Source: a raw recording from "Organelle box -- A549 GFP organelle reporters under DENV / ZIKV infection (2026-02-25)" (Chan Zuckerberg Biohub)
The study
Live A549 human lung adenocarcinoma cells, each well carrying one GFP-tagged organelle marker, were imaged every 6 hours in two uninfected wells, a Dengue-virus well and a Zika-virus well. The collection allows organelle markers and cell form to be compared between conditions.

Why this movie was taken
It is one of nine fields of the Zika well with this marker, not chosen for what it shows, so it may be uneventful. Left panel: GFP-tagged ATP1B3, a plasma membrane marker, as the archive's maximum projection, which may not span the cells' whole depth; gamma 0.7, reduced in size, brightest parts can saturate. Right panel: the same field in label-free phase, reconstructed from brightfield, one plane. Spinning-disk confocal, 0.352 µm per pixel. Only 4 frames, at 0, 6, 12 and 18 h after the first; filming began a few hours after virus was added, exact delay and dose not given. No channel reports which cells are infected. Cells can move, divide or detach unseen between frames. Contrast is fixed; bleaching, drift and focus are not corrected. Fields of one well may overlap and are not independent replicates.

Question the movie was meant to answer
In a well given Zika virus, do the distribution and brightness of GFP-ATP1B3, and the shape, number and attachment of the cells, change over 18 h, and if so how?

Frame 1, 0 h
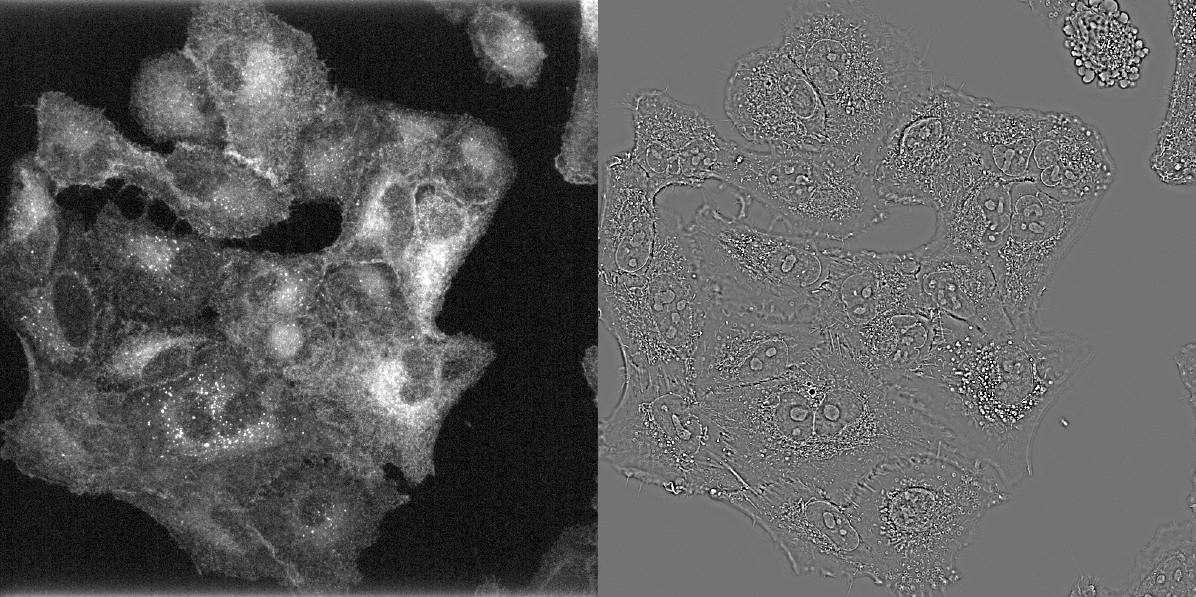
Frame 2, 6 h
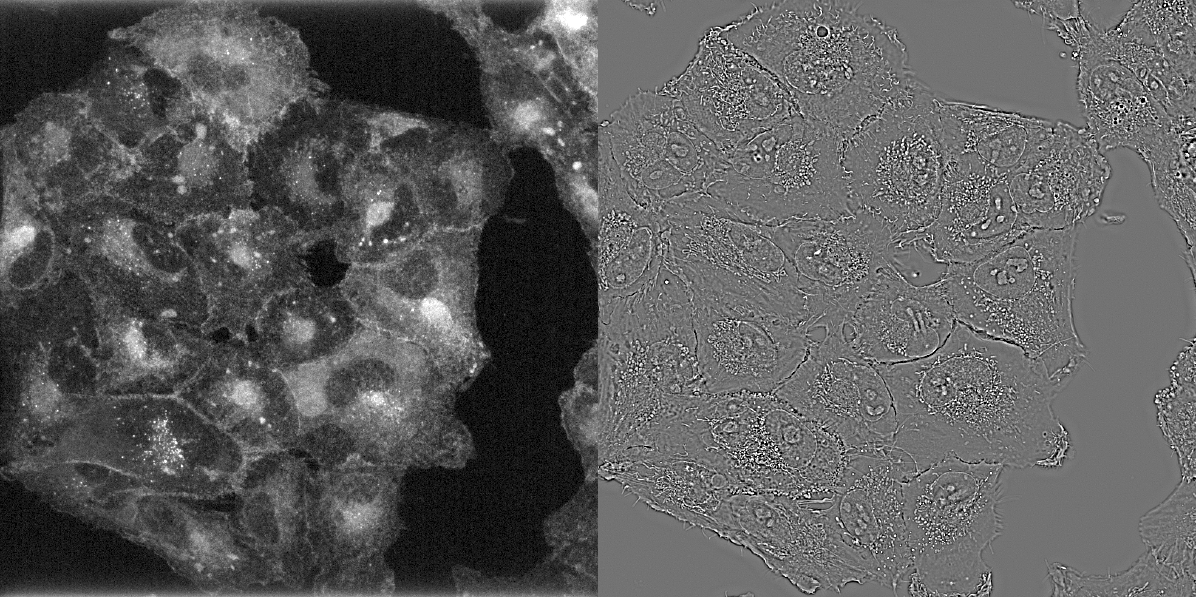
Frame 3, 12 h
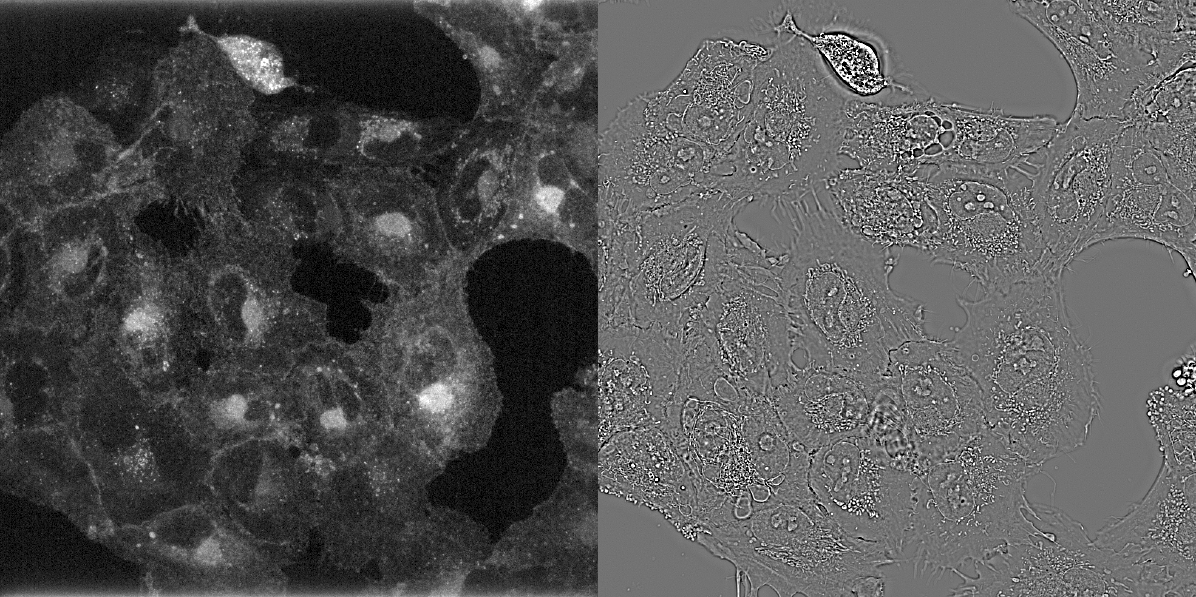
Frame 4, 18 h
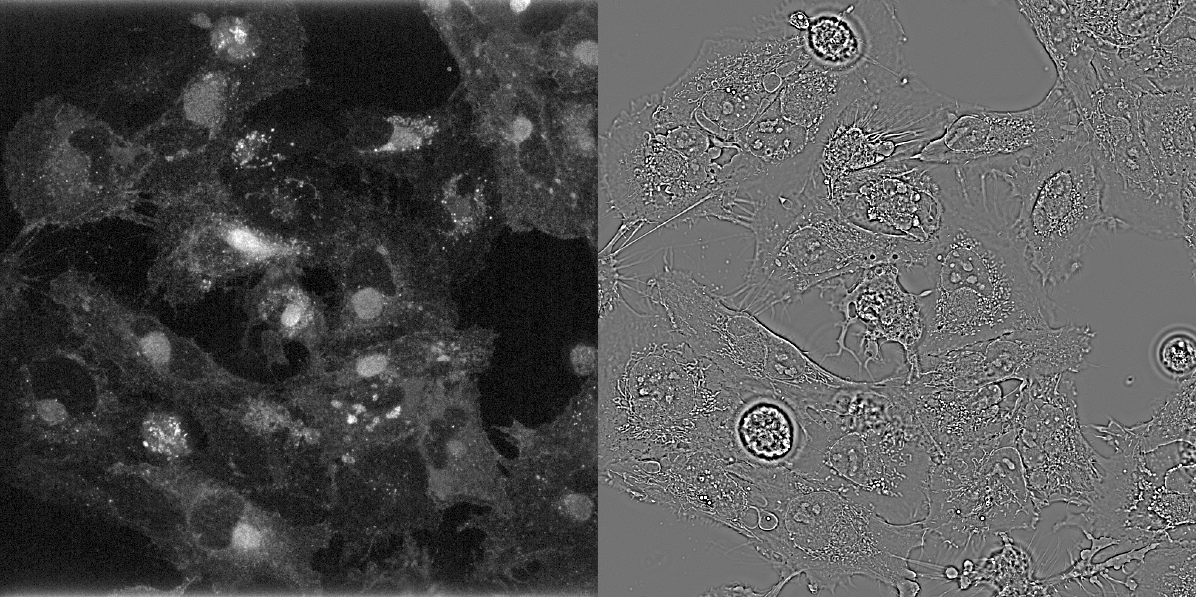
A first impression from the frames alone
A plasma-membrane pump subunit gathers in smooth, compact bodies that indent nuclei and exclude granules. Frames: broad GFP-ATP1B3 pools at 0 h give way to compact, fairly uniform bodies about 10 µm across. Some lie in a nuclear concavity, and the clearest match a granule-free, finely textured zone in phase. Knowledge: Zika remodels ER into perinuclear replication compartments, and β3 is made in the ER. Inference: β3 is held in, or swept into, this remodelled ER. If so, a host surface protein would be a live, label-compatible readout of the viral compartment. The smooth fill and exclusion of organelles suggest a packed membrane territory rather than an ordinary Golgi ribbon.

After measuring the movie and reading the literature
Zika-exposed cells keep a surface pump beside nuclei
In two fields of one Zika-virus well, a tagged sodium-pump subunit fades from most of the cell over 18 hours but persists in compact bodies about 10 µm wide beside the nucleus, which resemble the virus's known replication compartment and were almost absent from three uninfected fields.

What this movie cannot test comes first: no viral, ER or Golgi marker is present, infected cells are not identified, and there is one Zika well. Identity and mechanism are therefore inferred.

The sodium pump works at the cell surface, but its β subunit is made in the ER. In this Zika well, tagged β3 changes from a broad distribution to compact bodies beside nuclei. One rule finds 1, 10, 10 and 10 bodies in successive frames, mostly about 8-11 µm wide. A second Zika field gives 4, 7, 11 and 10. Three uninfected fields give 4 detections in 12 frames, all in one field, and none at a stricter cut. A Dengue field gives a few weak ones.

Label-free images support a new structure, imperfectly. Phase texture inside is below 0.8 of its surround in 44 of 58 Zika detections at 6-18 h, against 2 of 10 in Dengue and 1 of 4 in uninfected cells; cells recur between frames. By eye, about 8 of 17 overlays match a granule-poor zone clearly, and at least 5 show a concave nucleus. In the second Zika field, texture ratios of 0.95, 0.68, 0.84 and 0.91 do not deepen steadily.

'Gathers' overstates it. Median body brightness falls, while GFP elsewhere falls faster, by 58%; uninfected fields are nearly steady. The bodies hold only about 8% of the field's GFP at the end. Persistence amid loss is seen; movement into the bodies is not. Maximum projection could make a toroid or Golgi ribbon look smooth, so smooth fill is weak evidence, but projection does not explain the difference from controls or the single-plane phase zone.

The best explanation is the known Zika viroplasm: ER collected beside a bean-shaped nucleus within 24 h, later in Dengue, formed from converging ER clusters of 50-300 µm². The structure would thus be ordinary. New, as far as ten searches show, is only this pump subunit persisting in it. β retention in ER is known in alveolar and A549 cells under high CO2, which makes retention plausible but does not show it here.

The main rival is Golgi or endosomal membrane in or beside the viroplasm, where Golgi has been reported. Ordinary pools exposed by loss elsewhere explain part of the contrast. No paper accompanies the record. Staining for dsRNA or NS3, calnexin and GM130, Endo H digestion, and blind scoring of all fields would decide. I rate it a new case of a known kind.

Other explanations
1. Golgi or endosomes compacted in or beside the viroplasm (0.3). For: uninfected cells have a diffuse juxtanuclear pool; Golgi is published at the viroplasm core or surface. Against: in the clearest cells GFP fills the whole fine-textured zone. Not excluded.
2. Ordinary juxtanuclear pool exposed as other GFP fades (0.15 as the whole explanation). For: body brightness falls and 'share' rises mainly because the rest is lost. Against: granules are displaced and some nuclei indented. It certainly explains part of the contrast.
3. Stress, lysosomes, aggresomes or dying cells (0.1). For: cells round up at 18 h; some GFP is granular or very bright, especially in ZIKV_1. Against: bodies are already present at 6 h in flat, attached cells.
4. Well difference not due to virus (0.05). For: one Zika well only. Against: fields start near control brightness and change with time; two control wells agree.
5. Imaging or processing artefact (<0.05). Maximum projection stacks membranes at different heights and could merge a toroid or ribbon into a smooth disc, so smoothness is not secure; gamma and reduction in size were partly handled by inverting gamma and using ratios. It does not explain the control difference or the label-free zone, which is a single plane.

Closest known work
Nearest: PMC8699624 (opened). Same: Zika ER compartment beside a concave nucleus, 23% of infected cells at 12 h and 79% at 24 h, DENV slower. Differs: SNB19 cells, ER and viral stains. Left as new: only the presence and persistence of ATP1B3-GFP in such a body, and its visibility in label-free phase in this data.
PMC10754076 (opened): live ER reporter in HeLa, clusters converge into 50-300 µm² main compartments, DENV too; no surface protein in passages read.
PMC13517270 (opened): NS3 builds a similar ER-recruiting body, Golgi at surface or core; no sodium pump in passages read.
PMC7073107 (opened): high CO2 retains Na,K-ATPase β in ER of alveolar/A549 cells and lowers surface pump; no virus.
PMC7363852 (opened): pump inhibitors block Zika; no pump localisation in passages read.
PMC11637433 (opened): Zika alters host membrane-protein synthesis; no ATP1 match.
Abstract only: PMC8435300 (Golgi barely visible, ER factories), PMC7708840 (dense central ER matrix), PMC9640912 (live ER reporter in DENV).

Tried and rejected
1.5x blob cut: not specific, up to 6 detections in control frames and 7 at 0 h in ZIKV_1. Small 1.7-5 µm spots (main 40, 68, 83, 81; uninfected 26-50) as evidence of merging clusters: rejected, since puncta and late fragments are mixed and merging cannot be tracked at 6 h; Dengue also reaches 69. Within-frame correlation of GFP contrast with texture: inconsistent sign, so it gives no dose relation. Steady deepening of granule exclusion: not found in ZIKV_1. 'Gathers', smooth 'packed membrane territory': not established. Nuclear concavity was judged by eye only.

